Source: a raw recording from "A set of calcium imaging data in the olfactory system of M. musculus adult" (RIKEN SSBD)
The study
The authors use in vivo two-photon GCaMP imaging in adult mice to record sensory neuron cell bodies, their axon terminals in glomeruli, and mitral/tufted cell dendrites and cell bodies, comparing activity during nasal airflow (natural breathing, artificial sniffing or continuous flow) and during odors at several dilutions.

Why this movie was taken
It is one of a series of short scans of the dorsal olfactory bulb in an anesthetized mouse, showing mitral/tufted cell dendrites in glomeruli with GCaMP3 (brighter when calcium rises). No odor is listed, and sniff times and airflow condition are unknown. Both panels show the same 509 x 56 µm strip, 0.66 µm per pixel. Top: fluorescence in gray, lightly smoothed. Bottom: dF/F against the mean of the whole movie, 5 µm blur (black no change; red, yellow, white increasing; blue, cyan decreasing). 120 frames, 0.061 s apart, 0.0 to 7.3 s. Because the baseline is the movie's own mean, colors show only relative change; detector offset is not subtracted, and motion and bleaching are not corrected. Individual glomeruli are not labeled.

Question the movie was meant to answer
Without a listed odor, does calcium in mitral/tufted dendrites change over time, and if so, where and with what timing?

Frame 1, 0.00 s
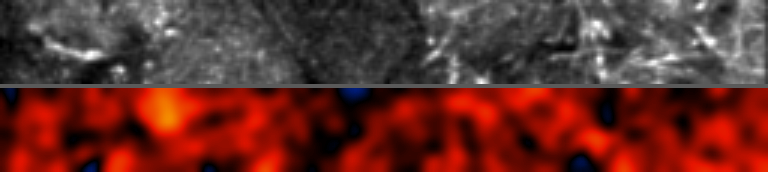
Mitral and tufted cells, the output neurons of the olfactory bulb, are being filmed where their apical dendrites branch into glomerular tufts. Each glomerulus collects axons from sensory neurons expressing one odorant receptor. Those axons release glutamate onto the tufts, while periglomerular and short-axon cells shape the response through inhibition. Calcium entering through glutamate receptors and voltage-gated channels brightens GCaMP3, which smooths fast spiking. Known work shows that nasal airflow alone can drive sensory neurons, partly through their mechanosensitivity, so tufts may follow breathing without added odor; breathing runs at about 2 to 4 Hz in anesthetized rodents [PMC7378796]. The scan tests whether they do so here, and whether glomeruli differ.

Resting GCaMP3 already outlines the tissue: fine-grained neuropil, probably tuft dendrites, lies beside a dim, weakly labelled territory, and thicker bright processes, probably dendritic branches, cross the neuropil beyond it. Calcium signal starts about 6% above the movie mean across most of the strip, most strongly in neuropil beside a cluster of bright puncta. That focus could be a tuft caught during activity, but a single noisy frame cannot show this. Three other scans of this series also open 5 to 9% above their means, so a start-of-scan effect such as rapid bleaching probably explains much of the elevation; a shared sniff-driven or spontaneous rise remains possible.

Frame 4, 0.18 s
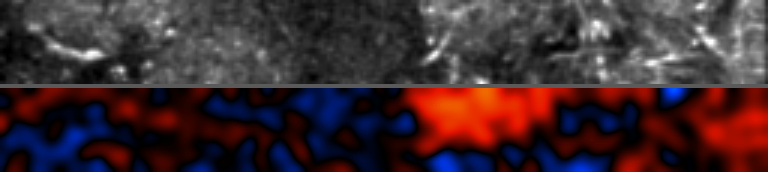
One patch of tuft neuropil, just beyond the dim territory, has raised its calcium while most of the strip has fallen back towards the movie mean. The rise is faint at 0.12 s and fills the patch by 0.18 s. It stops sharply at the dim territory's edge and spans roughly 100 µm, about the width of a glomerulus, so this is probably sister mitral and tufted cells sharing one tuft compartment. Their common sensory input, gap junctions and glutamate spillover are known to synchronize such dendrites. A sniff-driven volley or a spontaneous burst could have triggered it; without sniff times these cannot be separated. The bright branches barely move, so displacement is a poor explanation for the patch.

The focus beside the puncta faded steadily through these frames, which fits calcium decaying after earlier activity. The wider drop is fast, but other scans of this series start high and fall similarly within their first half second. Rapid bleaching or another start-of-scan effect therefore probably dominates it, with any shared calcium decay added on top.

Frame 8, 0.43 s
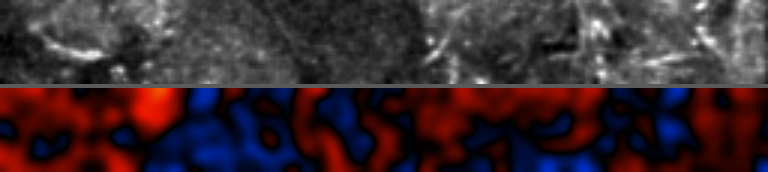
The active tuft compartment has completed a brief calcium transient: its signal peaks near 0.25 s, weakens through 0.37 s and is almost back at the movie mean by 0.43 s. This volley of excitatory drive has probably ended, letting pumps and buffers clear calcium, perhaps helped by periglomerular inhibition. From first rise to near-return takes about 0.3 s, which suits one short volley better than sustained drive. Whether it belongs to a breathing rhythm depends on its recurring.

Across the dim territory, a second patch of neuropil, around puncta near the curved dendritic process, becomes clearly elevated at 0.31 s. Its brightest part is still raised at 0.43 s, while the first patch declines. Its peak trails the first by only about one frame, 0.06 s, so separate glomeruli may be active almost together, with slower decay in the second. In other recordings, glomeruli lock to different phases of the breath, but independent spontaneous activity fits equally well. The thicker branches hold their positions, though a slight focal shift could contribute to this smaller rise.

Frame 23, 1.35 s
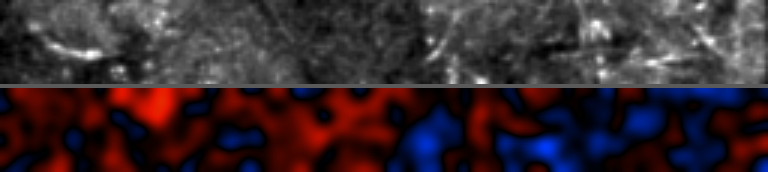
The tuft compartment beyond the dim territory fires twice more, with clear calcium rises at 0.61 to 0.67 s and at 0.92 to 0.98 s. The second climbs nearly 10 percentage points from a low at 0.80 s and fills most of the compartment. With the 0.25 s peak, this makes three rises about 0.35 s apart, a rate near 3 Hz and within the breathing range of anesthetized rodents [PMC7378796]. Successive sniff-driven glutamate volleys are therefore likely, although no breath was recorded. A fourth rise, at 1.35 s, is weak and only returns the compartment to its mean.

Neuropil around the puncta keeps the same beat, raised near 0.67, 0.98 and 1.35 s and low between, trailing the compartment by no more than about a frame. These territories probably share one pacemaker, most simply the breath.

Between 1.04 and 1.23 s most of the strip drops together, which is the trough of this cycle. The dim territory changes little, which argues against a uniform detector change. The thick branches fall too, so slight focal movement may add to the swing.

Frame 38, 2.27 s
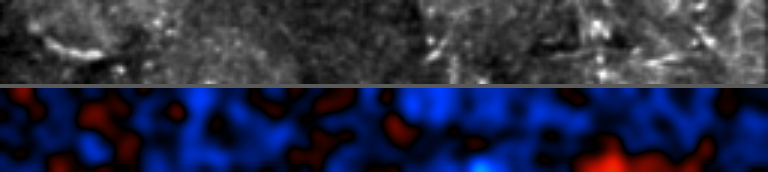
A second compartment, in the bright neuropil at the far end of the strip beyond the thick branches, fires the strongest calcium transient so far. It is near the mean at 1.66 s, peaks about 13% above it at 1.84 s, is still raised at 1.96 and 2.09 s, and has gone by 2.27 s. A fast rise with a slower fall suits a brief burst of tuft depolarization followed by calcium clearance. The event is local and the neighbouring branches hold still, which makes movement an unlikely cause. It is probably one glomerulus cut by the strip's edge.

The tuft compartment beside the dim territory keeps its own beat, rising weakly at 1.66 to 1.72 s and more strongly towards 2.09 s, again about 0.35 s apart. The far-end peak falls between these two rises, some 0.15 s after the first, so these tufts receive partly separate drive or fire at different breath phases. One event cannot tell which.

The strip-wide rise at 2.09 s and drop by 2.27 s are the crest and trough of the shared beat. A small stretch of dendrites beneath the thick branches instead rises later, peaking about 7% above the mean at 2.21 to 2.27 s.

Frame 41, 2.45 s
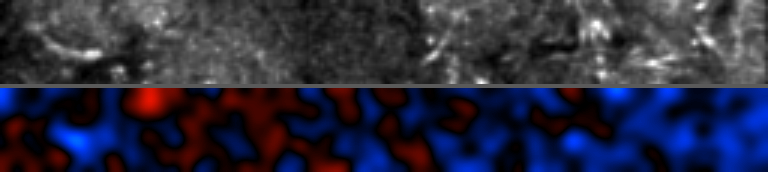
The tuft compartment beyond the dim territory gives another, smaller beat. Its calcium climbs from about 4% below the movie mean at 2.27 s to 1% above at 2.33 s, then slips below again by 2.45 s. Fine-grained neuropil on the opposite side of the dim territory rises with it, crests at 2.39 s and is still modestly raised at 2.45 s. The crest comes about 0.3 s after the last, so a weak breath-paced volley is likelier than flicker, even though each patch on its own is barely above noise.

The far-end compartment does not join. It stays below the mean through 2.45 s, so its burst was not followed promptly by another. Because bursts themselves raise this mean, a quiet tuft can sit below it without being inhibited.

The small stretch beneath the thick branches falls from its peak at 2.27 s to the mean by 2.39 s. Dendrites there may be clearing calcium after a brief local input, though its place beside bright branches leaves slight focal movement possible. A spot at the puncta brightens only at 2.45 s, too briefly to call activity yet.

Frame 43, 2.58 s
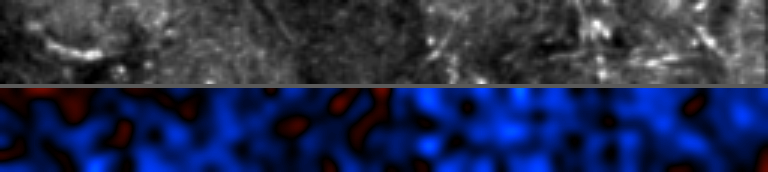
The tuft compartment just beyond the dim territory is in the trough between beats, its calcium settling well below the movie mean at 2.52 s and staying there at 2.58 s. The low signal fills much of the same neuropil that fired earlier and lessens at the dim territory, which stays nearer the mean, so a uniform detector change explains it poorly. Calcium has probably returned towards rest after the last volley; active inhibition is possible, but a mean raised by bursts would give the same reading.

On the opposite side of the dim territory, fine-grained neuropil loses its weak rise at 2.52 s and is mostly low by 2.58 s, falling together with the compartment. That shared timing makes a common, brief input more likely than noise. The spot at the puncta is already gone at 2.52 s, which makes it flicker. The far-end compartment also stays low but was so before, so it does not visibly take part in this fall. No tuft compartment starts a new transient.

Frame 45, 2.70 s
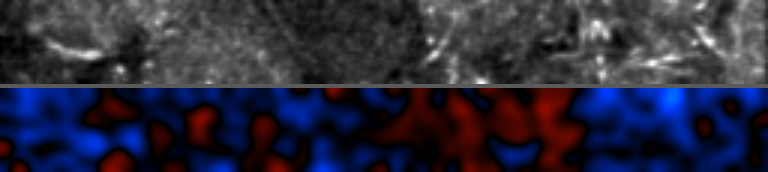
The tuft compartment beyond the dim territory is becoming active again, its calcium climbing from below the movie mean at 2.58 s to mixed, partly recovered values at 2.64 s and above the mean through most of its neuropil by 2.70 s. A new glutamate volley from sensory axons, or a spontaneous burst shared by sister cells, probably depolarizes these tufts. The preceding low therefore did not leave them unresponsive, which fits rest between volleys, although release from brief inhibition could also produce the rebound.

The rise stops near the thick branches, and the far-end compartment stays low, again suggesting separate drive. This locality and the nearly stationary branches argue against a detector change or large movement. Its faint spread into the dim territory may be out-of-focus light or noise. The upswing arrives about 0.35 s after the one at 2.33 s, on the schedule kept by the earlier beats, so breath-paced drive gains support over irregular spontaneous bursts.

Fine-grained neuropil across the dim territory is recovering from its low at the same time, though only patches of it exceed the mean yet.

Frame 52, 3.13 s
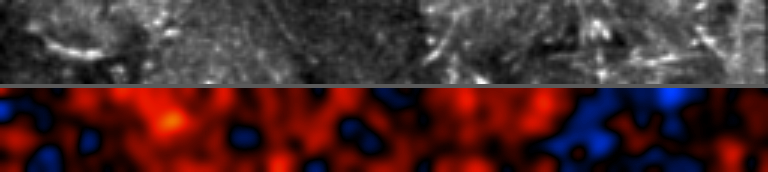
The tuft compartment beyond the dim territory completes one calcium transient and begins another. It stays raised at 2.76 s, is mixed by 2.82 s, low at 2.94 and 3.01 s, then climbs again through 3.07 to 3.13 s. The fine-grained neuropil on the other side follows a similar course, raised from 2.76 to 2.88 s, near the mean at 2.94 s and raised again by 3.07 s.

The strongest calcium now lies beside the puncta, building from a small focus at 3.01 s, probably as tuft dendrites there depolarize. Both territories peak roughly 0.35 s apart, matching the interval of the earlier beats. Repeated sniff-driven volleys reaching both territories remain the simplest explanation, although only a breathing record could prove it.

The dim territory also brightens, but slowly: it drifts up through 3.13 s without the dip the compartment shows at 2.94 s. Dendrites around the thick branches stay low. A uniform brightness change therefore cannot produce the beat, though scattered light or slight focal drift may feed the slow rise.

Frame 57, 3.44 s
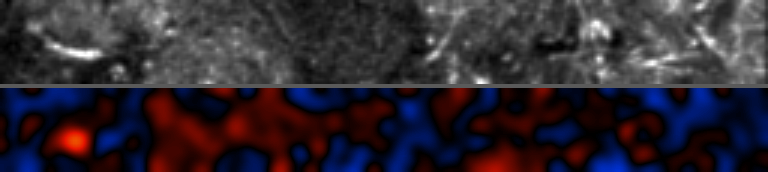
Both neuropil territories on either side of the dim region end their shared calcium rise: it weakens at 3.19 s, becomes patchy by 3.25 s and lies largely at or below the mean at 3.31 s. The fall fits calcium clearance after a brief volley, but the dim territory falls too, so a focal or detector contribution remains.

The focus by the puncta falls just as fast, from about 13% above the mean at 3.13 s to under 3% by 3.25 s, leaving only a small spot. Dendrites there were driven harder, with no sign that they clear calcium more slowly.

The curved dendritic process develops its own signal, faint around 3.19 to 3.25 s, then stronger through 3.44 s while the neuropil around it is mostly low. This may be calcium entering one dendritic segment independently of the tufts, although slight focal drift of so bright a structure could mimic it.

Fine-grained neuropil is modestly raised again at 3.44 s, about 0.3 s after its last peak and on time for the next beat. The tuft compartment only edges above its mean, so the volley reaching it is probably weak.

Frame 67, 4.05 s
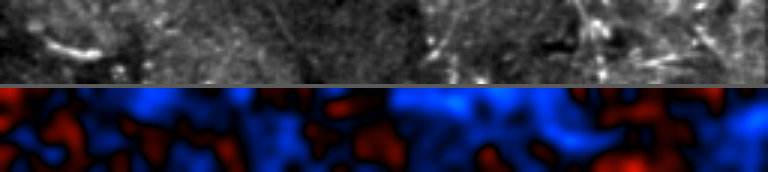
The tuft compartment beyond the dim territory keeps beating around a lowered baseline. It is well below its mean at 3.62 to 3.68 s, recovers by about 7 percentage points to just above the mean at 3.80 s, and is low again by 4.05 s. That excursion is about as large as many earlier beats, so the drive has not failed. Both lows stop sharply at the dim territory's edge and fill the neuropil that fired earlier, which suggests one glomerulus rising and falling together. Loss of drive between volleys is probably enough; presynaptic or periglomerular inhibition could deepen the fall.

Fine-grained neuropil across the dim territory follows it, raised at 3.50 s, low at 3.68 to 3.74 s, raised broadly from 3.80 to 3.93 s and mostly low by 4.05 s. Its crests since 2.76 s are about 0.35 s apart, which continues the breathing-like rhythm. The dim territory also brightens at 3.80 to 3.93 s, so part of this swing may be focal or detector-related.

The curved process peaks at 3.50 s, remains raised at 3.62 s, then loses most of its signal by 4.05 s. That persistence exceeds flicker and fits local dendritic calcium, though slight drift remains possible.

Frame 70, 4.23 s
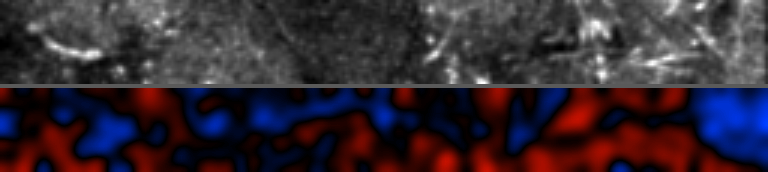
The tuft compartment beyond the dim territory delivers its next beat. Calcium recovers from well below the mean at 4.05 s, first along one side at 4.11 s, then through most of the neuropil by 4.17 s, and is still slightly above the mean overall at 4.23 s. The crest stays low in absolute terms because it starts from a deep trough, but the climb of about 6 percentage points is typical, and it comes 0.35 to 0.4 s after the last. Another breath-paced sensory volley is likely; inhibition lifting could add to it.

Dendrites around the thick branches rise further, forming a continuous raised zone at 4.17 and 4.23 s. The far-end compartment just beyond them instead stays low and deepens. That opposite course, with a sharp border, rules out a uniform detector change and again suggests separate drive, although slight focal movement could help brighten the branches.

Across the dim territory only neuropil near the puncta rises clearly with the compartment, at 4.17 to 4.23 s; the fine-grained neuropil stays close to its mean. The beat therefore keeps time but varies in how many tufts it visibly recruits.

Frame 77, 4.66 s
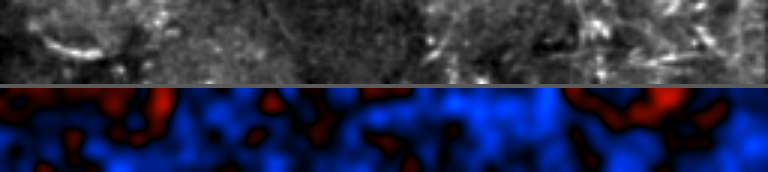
The tuft compartment beyond the dim territory passes through a full cycle: low at 4.36 to 4.42 s, slightly above the mean at 4.47 and 4.54 s, and broadly low again by 4.66 s. The crest, strongest along one side of the compartment, comes about 0.3 s after the previous one, so the breath-like beat continues, only smaller and on a low baseline. The first trough covers nearly the whole strip, including the weakly labelled dim territory, so lost sensory drive or shared inhibition may be joined there by a focal or detector change.

Neuropil around the puncta and curved process rises with this beat at 4.54 and 4.60 s, leaving mainly a focus beside the puncta at 4.66 s. Brief tuft input may explain this, but the rise at 4.60 s runs along one long side of the strip, crossing tissue borders, so a brightness change during scanning may contribute.

Beside the far-end compartment, which stays mostly low, a dendritic focus remains raised and peaks about 11% above the mean at 4.60 s, perhaps through local calcium entry or slight focal drift.

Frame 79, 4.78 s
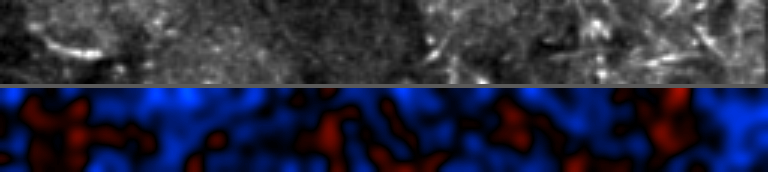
Calcium in the tuft compartment beyond the dim territory is starting up from the trough of its cycle: it is about 5% below the movie mean at 4.66 and 4.72 s and less than 2% below at 4.78 s, with a small central patch just above the mean. Returning sensory drive or lifting inhibition could produce this. The upturn falls where the earlier beats predict one, but similar patches appear in the dim territory in the same frame, so noise or a slight focal or detector change may help.

Near the puncta, the focus is gone by 4.72 s, so it was a brief input or flicker. Neuropil beside the curved process stays modestly raised through 4.78 s while the fine-grained neuropil is mostly low, so any drive there is probably local.

The most persistent signal is the dendritic focus beside the far-end compartment, weaker than at 4.60 s but still raised while that compartment stays low. Its duration exceeds flicker and fits sustained local calcium entry, though bright branches remain sensitive to focal drift.

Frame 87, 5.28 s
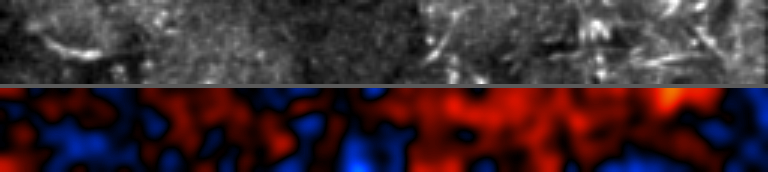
The tuft compartment beyond the dim territory beats twice, the second time as a large transient. It first rises at 4.85 to 4.91 s, turns patchy by 4.97 s and falls mostly below the mean at 5.03 and 5.09 s. By 5.21 s calcium fills most of the compartment, and by 5.28 s it is still high and reaches the dendrites around the thick branches. A rise this fast fits a synchronous glutamate volley or a burst shared by sister cells. The neighbouring dim territory stays mixed, so a uniform brightness change cannot account for it.

The two crests are about 0.35 s apart, the interval kept by every beat so far, and fine-grained neuropil is also patchily raised at 5.21 and 5.28 s. The rhythm has thus run without a break through the low stretch before this; what changes is the size of each beat and the baseline beneath it. Breath-linked drive of varying strength would do this.

The dendritic focus beside the far-end compartment stays raised even through the 5.09 s lull, while that compartment remains low. Local calcium entry probably sustains it, though focal drift of bright branches remains possible.

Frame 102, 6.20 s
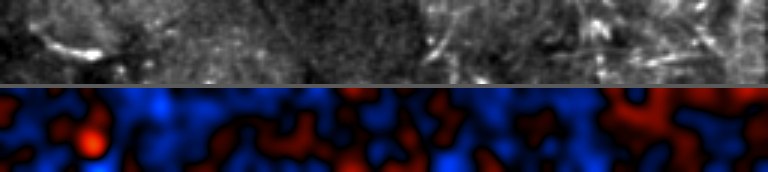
The tuft compartment beyond the dim territory keeps cycling: high at 5.28 s, below the mean at 5.40 s, high again at 5.58 s, low by 5.77 s, weakly raised at 5.95 s and low again by 6.13 s. The 5.95 s crest is small, a climb of about 4 percentage points, but on time, and fine-grained neuropil shows it too. That neuropil joins the 5.58 s beat more strongly and is still partly raised at 5.77 s. Breath-linked volleys of uneven strength fit this series.

The swing from high to low within 0.12 s is quick for GCaMP3, so clearance alone may not suffice, and breathing can move tissue in and out of focus. Yet the swing stays inside the compartment while the adjoining dim territory and bright branches change little, which favours calcium over movement.

The dendritic focus beside the far-end compartment remains raised, about 9% above the mean at 6.07 to 6.13 s, and weakens by 6.20 s. A new focus at the curved process's bright end, building from 5.9 s and strongest near 6.07 s, adjoins a low patch, suggesting slight displacement as much as local calcium entry.

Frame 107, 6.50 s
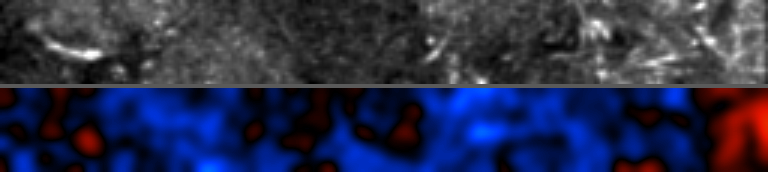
The far-end tuft compartment fires its second clear calcium transient, about 4.6 s after its first. Its calcium starts rising at 6.32 s, builds through 6.38 s, fills the compartment at 6.44 s, about 10% above the mean, and is weaker at 6.50 s. The signal stays high there while the rest of the strip falls, so a local burst of tuft depolarization is more likely than a detector change.

The compartment beyond the dim territory beats first, at 6.26 to 6.32 s, and is largely low by 6.44 s. Fine-grained neuropil peaks with it at 6.32 s, while much of the dim territory stays low. This shared rise comes about 0.35 s after the small one at 5.95 s, so no volley was skipped. Both far-end transients have now peaked roughly 0.15 s after a beat of the other compartment, which could mean a later breath phase, but two events cannot establish it.

The drop at 6.50 s is deepest in the compartment and fine-grained neuropil and hardly changes the already low dim territory, so it is mainly the trough of their cycle. The focus on the curved process persists but weakens, through local calcium entry or slight displacement.

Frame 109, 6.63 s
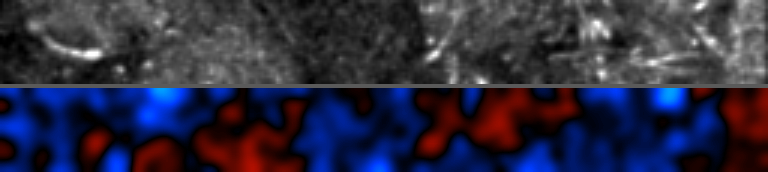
The tuft compartment beyond the dim territory and the fine-grained neuropil on its other side start rising together again. Both are mostly below the movie mean at 6.50 and 6.56 s, then patchily above it at 6.63 s, while the dim territory between them stays largely low. A uniform detector change would have raised all three, so a shared sensory volley depolarizing separate tufts is more likely. The rise comes 0.3 to 0.35 s after the last shared one, keeping the beat that has run since the start and adding support for breath-linked drive. The compartment's bright processes and its finer neuropil brighten in proportion, as expected if calcium rises in all labelled dendrites; small breathing movements may still contribute.

The far-end compartment declines through these frames but remains slightly raised. This gradual fall after its 6.44 s peak fits calcium clearance following a local burst, and it has not visibly joined the new rise, again pointing to partly separate drive.

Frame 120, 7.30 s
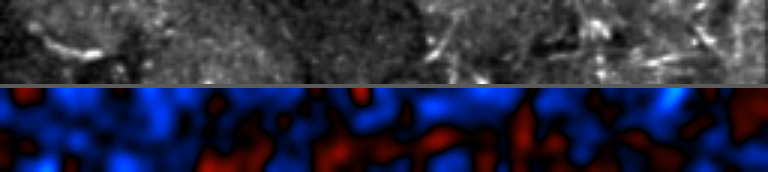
The fine-grained neuropil and the tuft compartment beyond the dim territory complete one shared calcium rise and then another. The first crests in both at 6.69 s and is patchy by 6.87 s, when the compartment is mostly low. Both rise again at 6.99 to 7.05 s and fall by 7.18 s. These are the last of about twenty beats, on average 0.35 s apart, or 2.8 per second, a plausible breathing rate under anesthesia [PMC7378796]. The dim territory follows only weakly, so breath-linked sensory volleys explain the beat better than a brightness change, though rhythmic focal motion could add to it.

The far-end compartment settles near its mean and shows no third transient, only fluctuations of about 1%.

Without a listed odor, dendritic calcium therefore changes locally and on a steady rhythm, but the absence of sniff times leaves its cause unproven. At 7.30 s, the weak signal along one long side crosses tissue borders, so it is probably not tuft activity.

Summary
Mitral and tufted cells receive glutamate from sensory axons on their glomerular tufts; the resulting depolarization admits calcium and brightens GCaMP3, while local interneurons can limit the response. Calcium signal started above the movie mean across most of the strip, as in three other scans of the series, probably in large part a start-of-scan effect.

The tuft compartment beyond the dim territory, probably one glomerulus about 100 µm wide, then rose and fell about twenty times, from 0.25 to 7.05 s, every 0.35 s. Fine-grained neuropil and the patch by the puncta, across the dim territory, kept the same beat, trailing by about 0.02 to 0.03 s. Beats varied in size, weak near 1.35, 3.44 and 5.95 s and strong near 0.95, 2.76 and 5.2 s, and the baseline sagged between 3.6 and 4.8 s, but none was clearly missing. The far-end compartment hardly followed the beat; it had two clear transients of its own, at 1.84 and 6.44 s.

Breath-paced sensory volleys shared by sister cells probably drove the beat. By 7.30 s the strip was mostly near or below its mean.

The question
Yes: without a listed odor, dendritic calcium signal changes over time and by place, and the main timing is a steady rhythm of 2.8 Hz. It is strong in the compartment and in the neuropil across the dim territory, but weak in the dim territory, thick branches and far-end compartment, with a sharp border at the compartment's edges.

That rate lies within the 2 to 4 Hz breathing of anesthetized rodents, in which most glomeruli and tufted cells lock to the sniff without odor [PMC7378796]. The other three scans show a similar rhythm, 2.75 to 2.9 Hz, and in one of them some patches peak about half a cycle apart, which a uniform brightness change cannot produce. The bright branches shift sideways at the same rate by less than 0.1 µm. Breathing probably moves the tissue slightly, so some focal contribution cannot be excluded. Without sniff times, the movie cannot prove that airflow caused the beat.

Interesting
1. A steady beat of uneven size. The interval hardly varies while the compartment's swing ranges from about 2 to 10 percentage points. Sensory drive may differ between breaths, or inhibition may scale it. I am confident of the rhythm, less of why it varies. Respiration recording, naris occlusion and a calcium-independent reference fluorophore would separate breath, drive and motion.

2. A far-end compartment off the beat. It barely follows the rhythm yet fired twice, each time peaking roughly 0.15 s after a beat of its neighbour. Its tufts may receive different receptor input, stronger inhibition or a later breath phase. I am moderately confident of the separate drive; two events cannot fix a phase. Longer imaging with receptor-axon labelling and local glutamate or GABA receptor block could test this.

3. Long-lasting dendritic foci. One beside the far-end compartment persisted from about 4.1 to 6.2 s. The curved process was raised mid-segment from about 3.2 to 4.0 s and at its bright end from about 5.9 to 6.4 s. Dendritic segments may sustain local calcium entry. Confidence is low because bright branches exaggerate focal drift. Fast volumetric imaging with a structural marker, then calcium-channel block, could decide.

